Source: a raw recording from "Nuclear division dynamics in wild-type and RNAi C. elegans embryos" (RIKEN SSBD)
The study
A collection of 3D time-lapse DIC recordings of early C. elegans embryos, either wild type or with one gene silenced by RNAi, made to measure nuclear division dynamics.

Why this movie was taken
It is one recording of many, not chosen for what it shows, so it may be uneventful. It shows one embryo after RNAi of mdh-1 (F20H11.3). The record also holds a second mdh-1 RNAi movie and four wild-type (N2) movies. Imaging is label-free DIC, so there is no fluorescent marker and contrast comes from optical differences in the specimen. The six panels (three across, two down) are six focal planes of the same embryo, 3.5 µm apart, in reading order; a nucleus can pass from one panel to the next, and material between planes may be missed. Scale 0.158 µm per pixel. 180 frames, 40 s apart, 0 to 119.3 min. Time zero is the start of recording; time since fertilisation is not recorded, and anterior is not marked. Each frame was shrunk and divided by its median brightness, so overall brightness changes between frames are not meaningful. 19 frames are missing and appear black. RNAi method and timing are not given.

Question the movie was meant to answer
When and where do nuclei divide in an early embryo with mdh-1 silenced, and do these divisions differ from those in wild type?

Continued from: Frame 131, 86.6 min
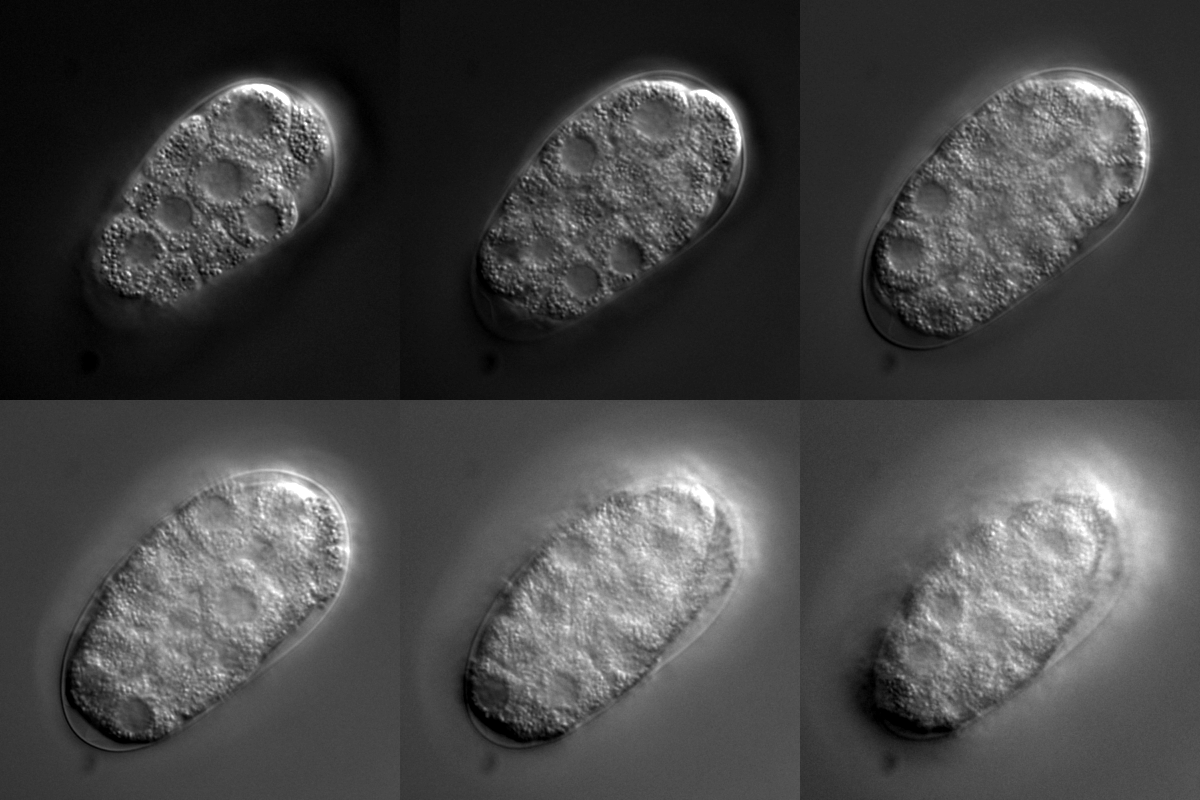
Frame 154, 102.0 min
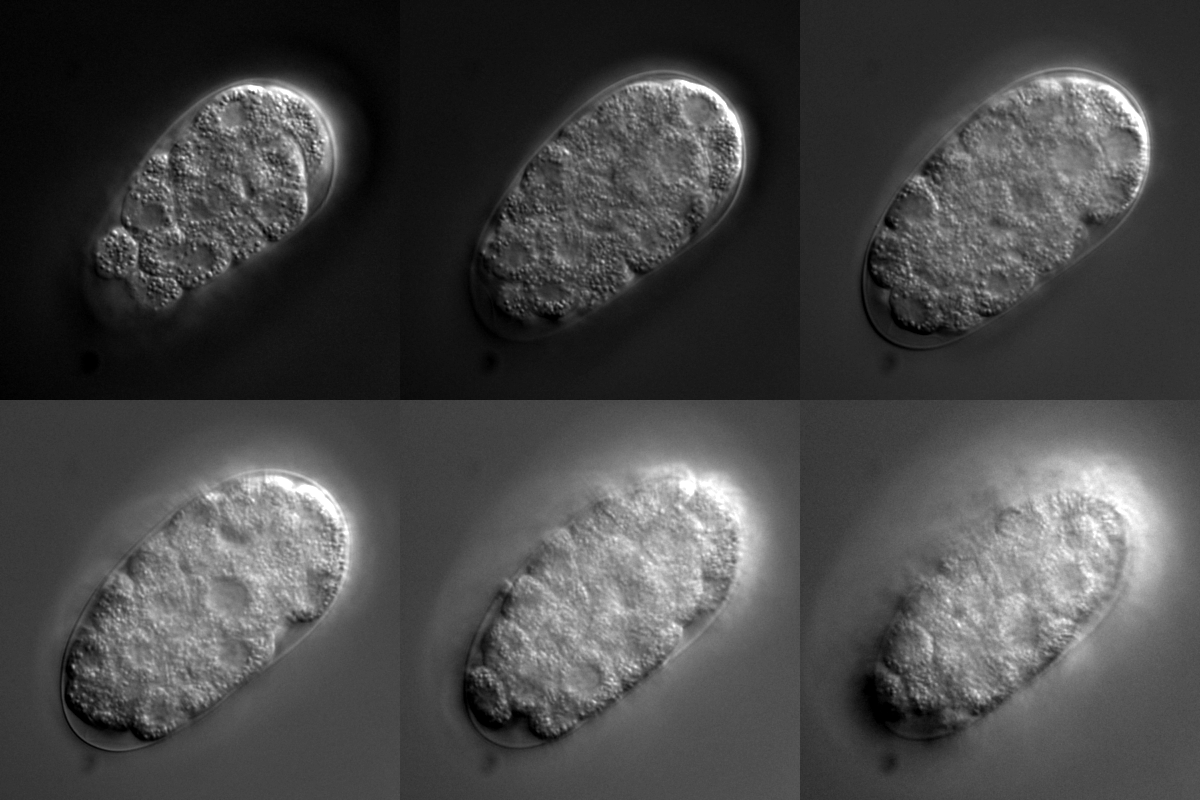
The embryo goes through a staggered round of cleavage while E's daughters finish moving inside. In the uppermost plane, the two largest posterior nuclei, which belong to C's daughters, widen and turn irregular from about 89.3 min, probably in prophase or envelope breakdown, and smaller cells replace them by 94.6 min. C's daughters thus divide roughly 30 min after C did. The AB nuclei at the anterior end stay round until 96.6 min, then stretch or fade by 99.3 min. By 102.0 min smaller cells with small re-forming nuclei occupy this region, and rounded lobes and clefts mark the surface, probably from mitotic rounding and cytokinesis. The AB cycle is now about 30 min after 17-18. Cycles lengthen and lose synchrony in normal embryos, so neither shows an mdh-1 effect.

The two E nuclei, near the flank at 74 min, reach the embryo's central axis by about 90-95 min, a total of 5-6 µm inward, and stay round throughout. Their long interphase fits other work, in which P2's signal raises the mitotic inhibitor WEE-1.1 in E and lengthens its daughters' cycle to about 40 min (PMC4152275). Ingression therefore proceeds after mdh-1 RNAi.

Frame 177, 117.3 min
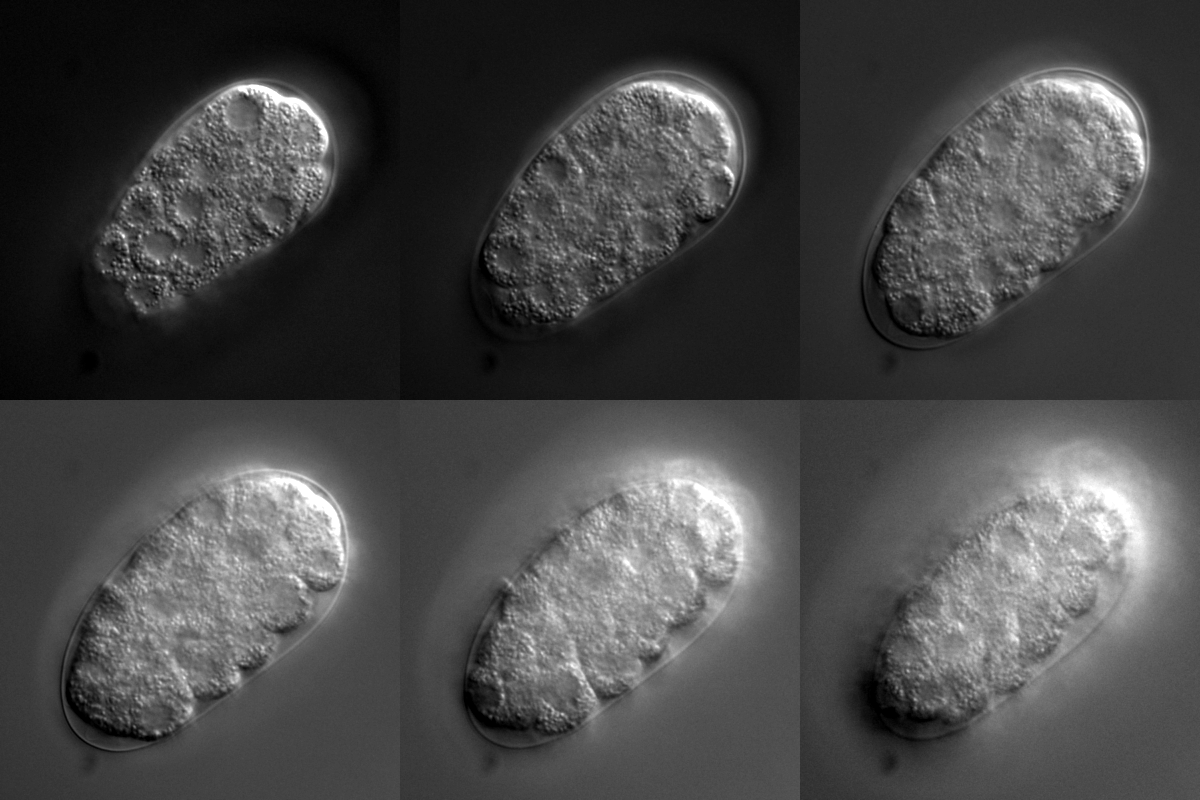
The embryo now combines interphase and active division, so its lineages have drifted further out of step. In the uppermost plane, cells born in the last round rebuild their nuclei, small at 102.0 min but wide, crisp discs by 117.3, probably through nuclear import. The rounded lobes there flatten together as postmitotic cortical tension relaxes.

Deeper, the flank from which E's daughters left changes most. One broad cleft deepens until about 109 min; then, between 112.0 and 117.3 min, a row of small rounded cells replaces the large smooth masses bordering it. This is probably mitotic rounding and cytokinesis, perhaps of MS descendants, although cells could also be sliding into the gap. A sharp boundary also sets off a large lobe at the anterior end.

The more anterior internal E nucleus stays round until about 109 min in its plane; a smooth patch just above it lasts to about 112 min and then goes. This is probably mitosis, about 50 min after E divided, although it could be leaving the plane. The more posterior E nucleus still appears round until about 116 min. Cleavage continues with no arrest after mdh-1 RNAi.

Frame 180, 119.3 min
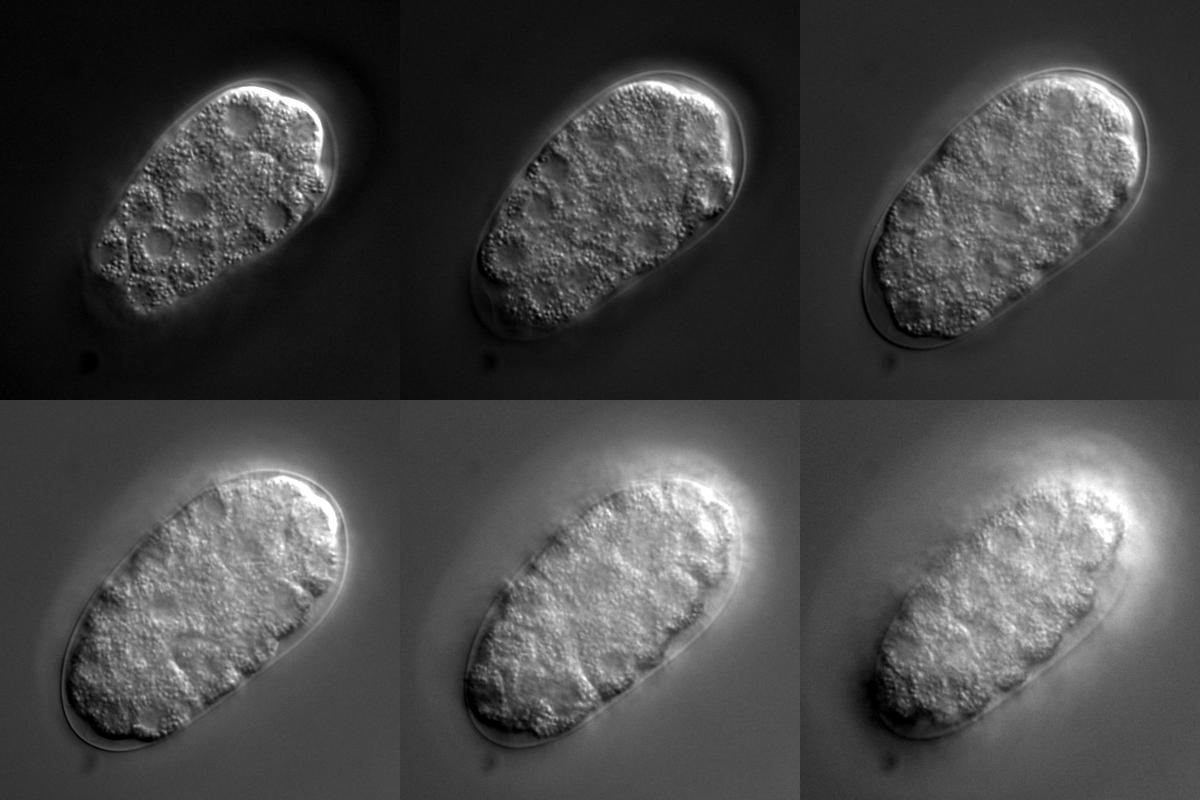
The flank cells are packing back together after their burst of rounding, while other cells further inside rebuild nuclei. In the middle planes, the row of small rounded cells is still separated by clefts at 118.0 min. By 119.3 min the cells have flattened and the clefts are much shallower. Such reversal within 2 min suggests that cortical tension is relaxing and adhesion is restoring contacts, which fits the end of mitosis better than cells simply sliding into a gap. Pale, rounded areas emerging in the third plane are probably daughter nuclei.

Toward the anterior end, a nucleus beside the surface is distinct at 118.0 min but lost from that plane by 119.3, and the cell outline becomes more angular. It may be entering mitosis or moving in depth. Several nuclei in the uppermost plane stay crisp, so cycles remain staggered.

The recording ends with cleavage continuing after mdh-1 RNAi, with the early division order intact and no lineage visibly arrested.

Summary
Maternal stores drive rapid cleavage of the zygote, while polarity gives its daughters different sizes and cell-cycle lengths. The adjacent pronuclei at 0 min centred and turned by 2 min and lost their outlines by about 4 min. Anaphase was visible at 6.0 min, and by 7.3 min the zygote was furrowing unequally into AB and the smaller P1. AB divided at about 21 min and P1 at 22.7 min, giving the four-cell arrangement by 25.3 min. ABa and ABp divided around 34-36 min, EMS at 38.7-39.3 min and P2, into C and the smaller P3, at 42.0-43.3 min. An eight-cell stage followed until the four AB granddaughters divided together near 50 min, leaving about twelve cells.

MS and E divided at about 57-61 min, C at about 62-63 min and the AB cells at 66-69 min, bringing the embryo to roughly 22-24 cells. MS daughters probably divided near 80 min. E's two daughters moved 5-6 µm inward from the flank between about 75 and 95 min, probably the first step of gastrulation. C's daughters divided at about 90-94 min and upper AB cells at about 97-102 min. At 119.3 min cleavage had not arrested, although I could not count the cells.

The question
Partly answered. Division times and places can be read through about 70 min for most lineages, mostly to within one or two frames except across gaps. The order is the normal one: AB, P1, ABa/ABp, EMS, P2, AB granddaughters, MS/E, C. P2 furrowed about 4 min after EMS, against 3-4 min in one of the dataset's wild-type embryos, and in a second wild-type embryo EMS also preceded P2; there is no P2 lag. The interval from the first furrow to EMS's furrow is about 31 min, against about 28 and 30 min in these two embryos. From the first furrow to the AB granddaughters' division it is about 43 min, against 39 min in the first. So the pace is at most slightly slow, and temperature or ordinary variation could explain it. With one RNAi embryo followed closely, two wild-type embryos compared only in early stages, and no knockdown measurement or stated temperature, an effect of mdh-1 on timing is not shown. Weak depletion or maternal enzyme could also hide one.

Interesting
1. E's daughters internalised and kept round nuclei for about 50 min before one was lost from view, against the 40-42 min cycle reported for wild type (PMC4152275). Confidence is high for the inward movement, moderate for the identity and low that the cycle is longer, since that nucleus could have left the plane and the whole embryo may be slow. Lineage tracing with a histone marker at fixed temperature, in control and RNAi embryos, would test it.

2. P2 slid along ABp around 30-31 min and was back at the posterior end by 34.7 min. A temporary loss of adhesion or a rise in cortical tension could explain this, as could slippage in the shell. I am confident of the movement but not its cause. Myosin and E-cadherin imaging with varied compression would separate these.

3. C's daughters divided at the posterior surface (90-94 min) before the AB cells at the anterior surface (97-102 min), although both cycles lasted about 30 min. The order probably reflects C's own division a few minutes before the AB round rather than position. Confidence is high for the order and moderate for this cause. Tracking all upper nuclei in several embryos, with cell volumes, would test it.

